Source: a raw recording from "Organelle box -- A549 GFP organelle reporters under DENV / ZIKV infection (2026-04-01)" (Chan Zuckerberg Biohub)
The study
Live A549 human lung adenocarcinoma cells, each well carrying one GFP-tagged organelle marker (SEC61B, TOMM20, EEA1 or CLTA), were imaged in 3D every 6 h on a spinning-disk confocal. With this marker there are uninfected (wells A1, A2), Dengue virus (A3, A4) and Zika virus (A5, A6) fields.

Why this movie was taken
It is one of 17 Zika virus fields with this marker, part of a systematic collection and not chosen for what it shows; it may be uneventful. Well A5. Left panel: GFP-SEC61B, an endoplasmic reticulum marker, as a maximum projection that may not span the whole cell depth. Right panel: label-free phase, one plane. 0.352 µm per pixel. Four frames, at 0, 6, 12 and 18 h after the first; filming began a few hours after virus was added, and the dose is not given. No channel reports which cells are infected. Contrast is fixed across movies, gamma 0.7; the brightest parts can saturate. No correction for bleaching, drift or focus. Cells can move, divide or detach unseen between frames. Predicted nucleus and membrane channels are not shown.

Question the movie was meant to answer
Do the distribution and brightness of the SEC61B signal, or cell shape and number, change over 18 h in a Zika-virus-exposed well, and how does this compare with uninfected wells?

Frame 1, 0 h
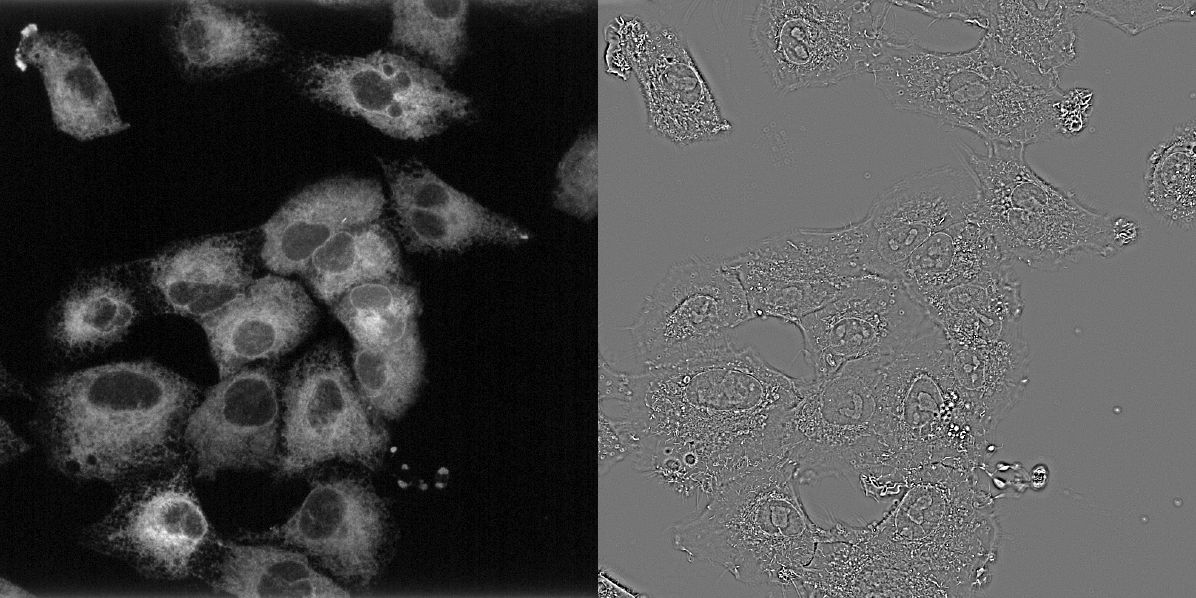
These A549 cells carry out secretory and membrane protein synthesis in an endoplasmic reticulum (ER) continuous with the nuclear envelope. GFP-SEC61B, a subunit of the Sec61 channel that passes nascent proteins into or across the ER membrane, marks that whole membrane system. Zika virus depends on it: in other work, its RNA is translated at the ER into a polyprotein, and viral nonstructural proteins bend ER membrane into replication vesicles, often gathering and distorting the ER beside the nucleus. The experiment probes whether such remodelling, or cell damage, emerges over 18 h.

At this start, a few hours after virus addition, most cells keep an ordinary ER: dense around the nucleus, thinning to an open meshwork at the spread margins, with a fine rim outlining many nuclei. The cells are mostly flat and joined in an island, with nucleoli visible in phase. Marker level differs between neighbours, probably from uneven expression and cell thickness. Two cells concentrate ER beside the nucleus. This could be an early viral effect, but stress or normal variation would look the same, and nothing identifies infected cells. A cell above the island carries small ER-rimmed bodies beside its nucleus, about as dim inside as the nucleus itself, so they are probably micronuclei or nuclear lobes. True vacuoles, almost free of marker, lie at the margin of one large island cell. Clumped, blebbed material by a few cells suggests some death or shedding already.

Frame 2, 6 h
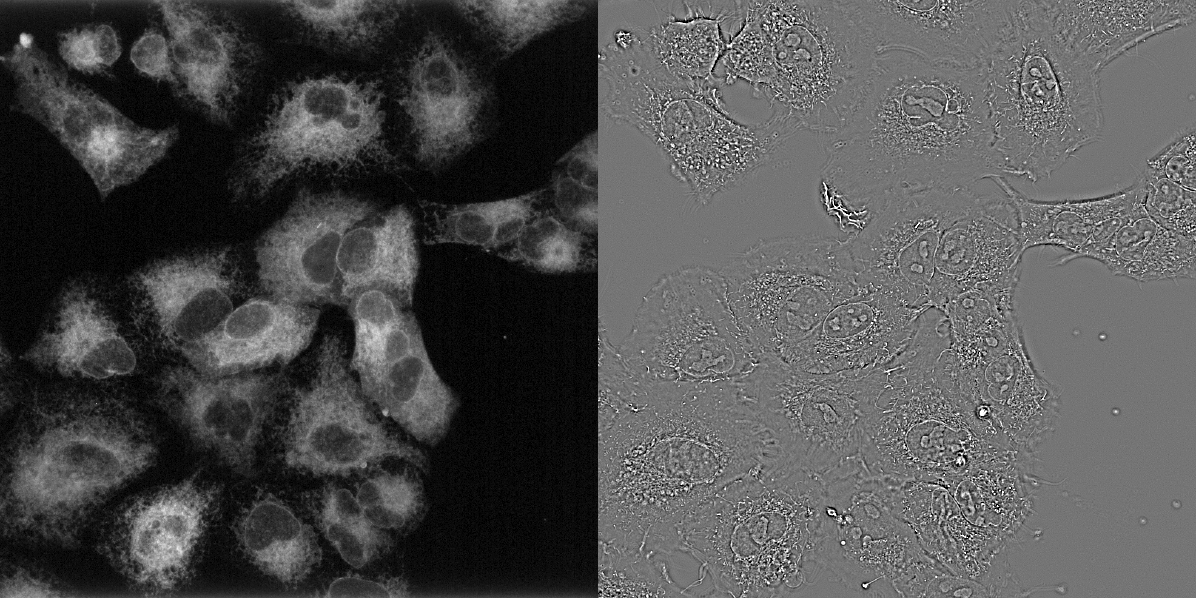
The A549 cells are still migrating and spreading, and they carry a largely intact ER with them, so no field-wide remodelling or cell loss is evident. The island's cells have shifted together and closed most of its gaps; the share of the field covered by marked cells has risen from about 46% to 58%. Many keep an ER dense near the nucleus and a clear tubular mesh toward the margins, most openly in the broad cell above the island.

The focal ER concentrations have not simply grown: one of the two seen earlier is now spread around its nucleus, and the other is slightly weaker. Meanwhile the elongated cell at upper left has gained a dense patch beside its nucleus, and a cell in a group near the right edge has a weaker, rounded juxtanuclear patch with a dimmer centre. These could be early replication-membrane buildup, but they could equally be ER gathered near the cell centre or piled up in a thicker region as the cell moves. The ER-rimmed bodies beside one nucleus persist in part, which favours micronuclei or nuclear lobes.

Small, closely paired cells at upper left and in the lower island may be recent daughters, though no division was captured.

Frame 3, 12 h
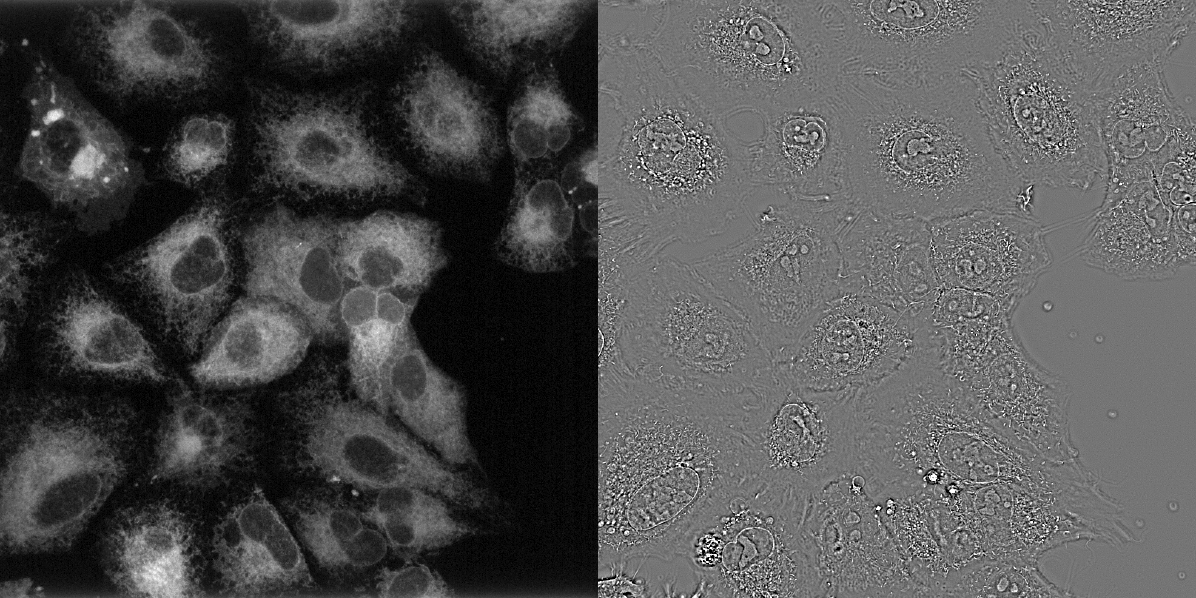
At least two cells now reorganise their ER far more than their neighbours. In what is probably the same upper-left cell that had a dense patch at 6 h, SEC61B has condensed into a bright compact mass, roughly 12 µm across, beside the nucleus, with smaller bright bodies elsewhere. The rest of its cytoplasm is a dim haze with only remnants of mesh. The cell's total signal has not risen and its spread area is nearly unchanged, so marker has probably been redistributed into packed membrane. This strengthens the replication-compartment reading over simple piling up in a thicker region. In other work, Zika-infected cells gather ER into perinuclear replication compartments (PMC10754076), and infected A549 cells cluster replication vesicles on one side of the nucleus (PMC13288479). ER whorls formed under stress could look similar. The cell remains spread and attached, with coarse granules around its nucleus.

A second altered cell, cut by the right edge, holds a dense mass and a few small beads against nearly empty cytoplasm. A lower-left island cell shows a smaller juxtanuclear focus, a weaker candidate. Most other cells keep reticular ER and continue to move and spread, without evident field-wide loss. This unevenness would fit asynchronous or sparse infection, but nothing confirms which cells are infected.

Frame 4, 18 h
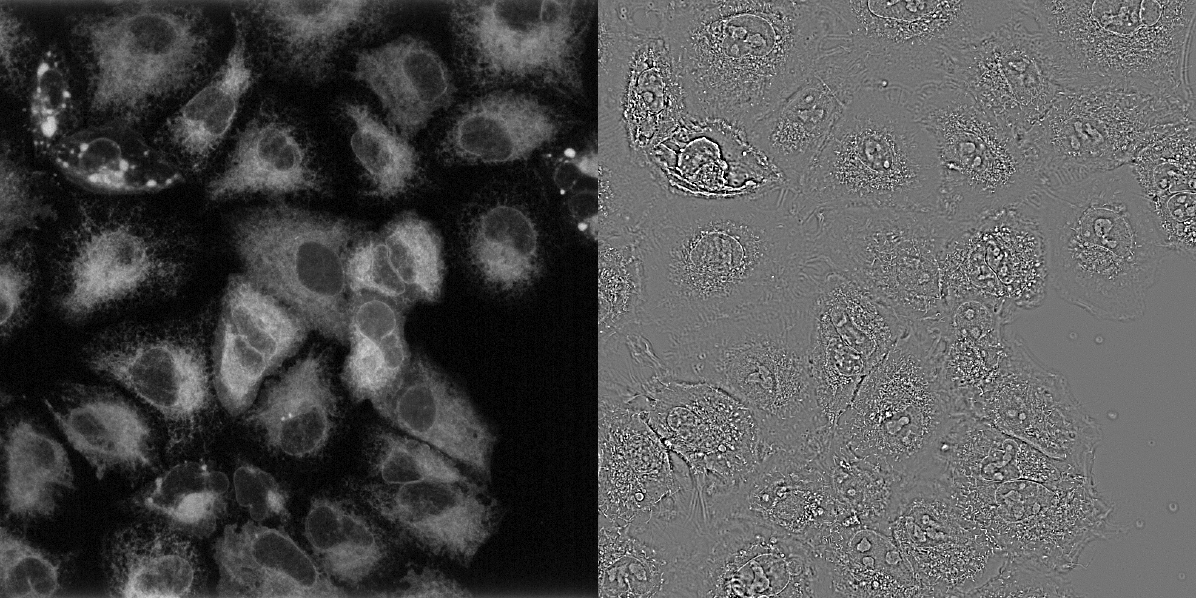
Severe ER reorganisation now involves several cells. At upper left, two adjacent cells carry SEC61B in bright globular bodies, mostly 2–4 µm across, against dim, mesh-poor cytoplasm. They may be daughters of the single altered cell seen at 12 h, or one may be a neighbour altered since. One is curved, with strongly contrasted edges in phase, suggesting retraction and cell stress, though it remains attached. The cell at the right edge, already altered at 12 h, now has larger and brighter bodies. The weaker lower-left candidate has probably developed into a sharper juxtanuclear mass with small satellites, beside another cell with a patch.

This persistence and appearance in more cells fit advancing, asynchronous Zika remodelling, with ER membrane packed into compact compartments. No cell in three uninfected fields develops comparable sets of bodies over the same 18 h, which argues against the marker or culture alone causing them. Stress-driven ER whorls, within or without infection, remain possible because infected cells are unlabelled.

Most cells keep reticular ER, without obvious field-wide loss. A central island cell now shows two closely apposed, ER-rimmed nuclear profiles; division, lobing or overlap could produce them, and uninfected cells show similar pairs.

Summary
The ER of these A549 cells makes secretory and membrane proteins and is continuous with the nuclear envelope; GFP-SEC61B marks its membrane. In other work, Zika virus translates its genome there and bends ER membrane into replication compartments. At 0 h, most cells had dense perinuclear ER thinning to a peripheral mesh, with a few ER concentrations of uncertain meaning. By 6 h, the cells had moved and spread with this organisation intact; one upper-left cell had a diffuse patch beside its nucleus and a right-edge cell a weaker one. By 12 h, what is probably the same upper-left cell had packed SEC61B into a compact juxtanuclear mass and smaller bodies, leaving dim, mesh-poor cytoplasm; a cell cut by the right edge had a dense mass with small beads, and a lower-left cell a weaker focus. By 18 h, two adjacent upper-left cells, the right-edge cell and probably the lower-left candidate carried bright bodies. One was curved with strong phase edges, suggesting stress. Most others kept reticular ER, and the field became more populated.

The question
Largely answered for this field. SEC61B distribution changes strongly in a minority of cells: two at 12 h and several by 18 h, against largely ordinary ER at 0 and 6 h. Brightness rises locally in the compact bodies while the surrounding cytoplasm dims, and the upper-left cell's total signal did not rise from 6 to 12 h, which suggests redistribution. Mean signal over marked cells falls slightly, by about 12%, as they spread. Shape changes most clearly in the curved cell at 18 h. Roughly 20 cells lie in or partly in the field at 0 h and nearly 35 at 18 h, through division, migration or both; covered area rises from 46% to 67%, against 45–53% to 74–76% in three uninfected fields from two wells, so the population grows or spreads much as controls do, although unseen detachment is possible. Those uninfected fields show paired or lobed nuclei and occasional bright specks, but no cell with sets of bright bodies in emptied cytoplasm. Two fields of a second Zika well do show them, in more cells, some with large vacuoles. The change is therefore associated with Zika exposure in these few fields, although infection of individual cells remains unlabelled and the wells are few.

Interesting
First, the two strongly altered upper-left cells at 18 h are neighbours where one was seen at 12 h. The altered state may have been inherited through division or have appeared separately in a neighbour. The adjacency is clear, its origin uncertain; imaging every 10–15 minutes with an infection reporter, plus lineage tracking, would separate these.

Second, altered cells lose peripheral mesh as bright bodies form, suggesting that packed membrane is built partly from existing ER. In other work on Zika-infected cells, scattered ER clusters converge into a perinuclear compartment (PMC10754076); here one large mass precedes many separate bodies, although 6 h sampling and uncertain cell identity leave the order open. Strong ER stress alone also forms whorls containing Sec61, and raising SEC61B expression did not promote them (PMC8026990), so stress is a better rival explanation than the tag. I am moderately confident of redistribution, but not of its mechanism. Staining for double-stranded RNA and viral NS3, correlative electron microscopy, and stress-pathway reporters could distinguish replication membranes from stress whorls.

Third, some island cells at 18 h have bright ER lines between or across closely apposed nuclear profiles, and one cell at 0 h had small ER-rimmed bodies resembling micronuclei. These could be nuclear folds, binucleation or division errors. Uninfected cells show the same profiles, so they are probably a baseline trait of this line and not a viral effect; DNA staining, 3D stacks and counts across wells would test this.

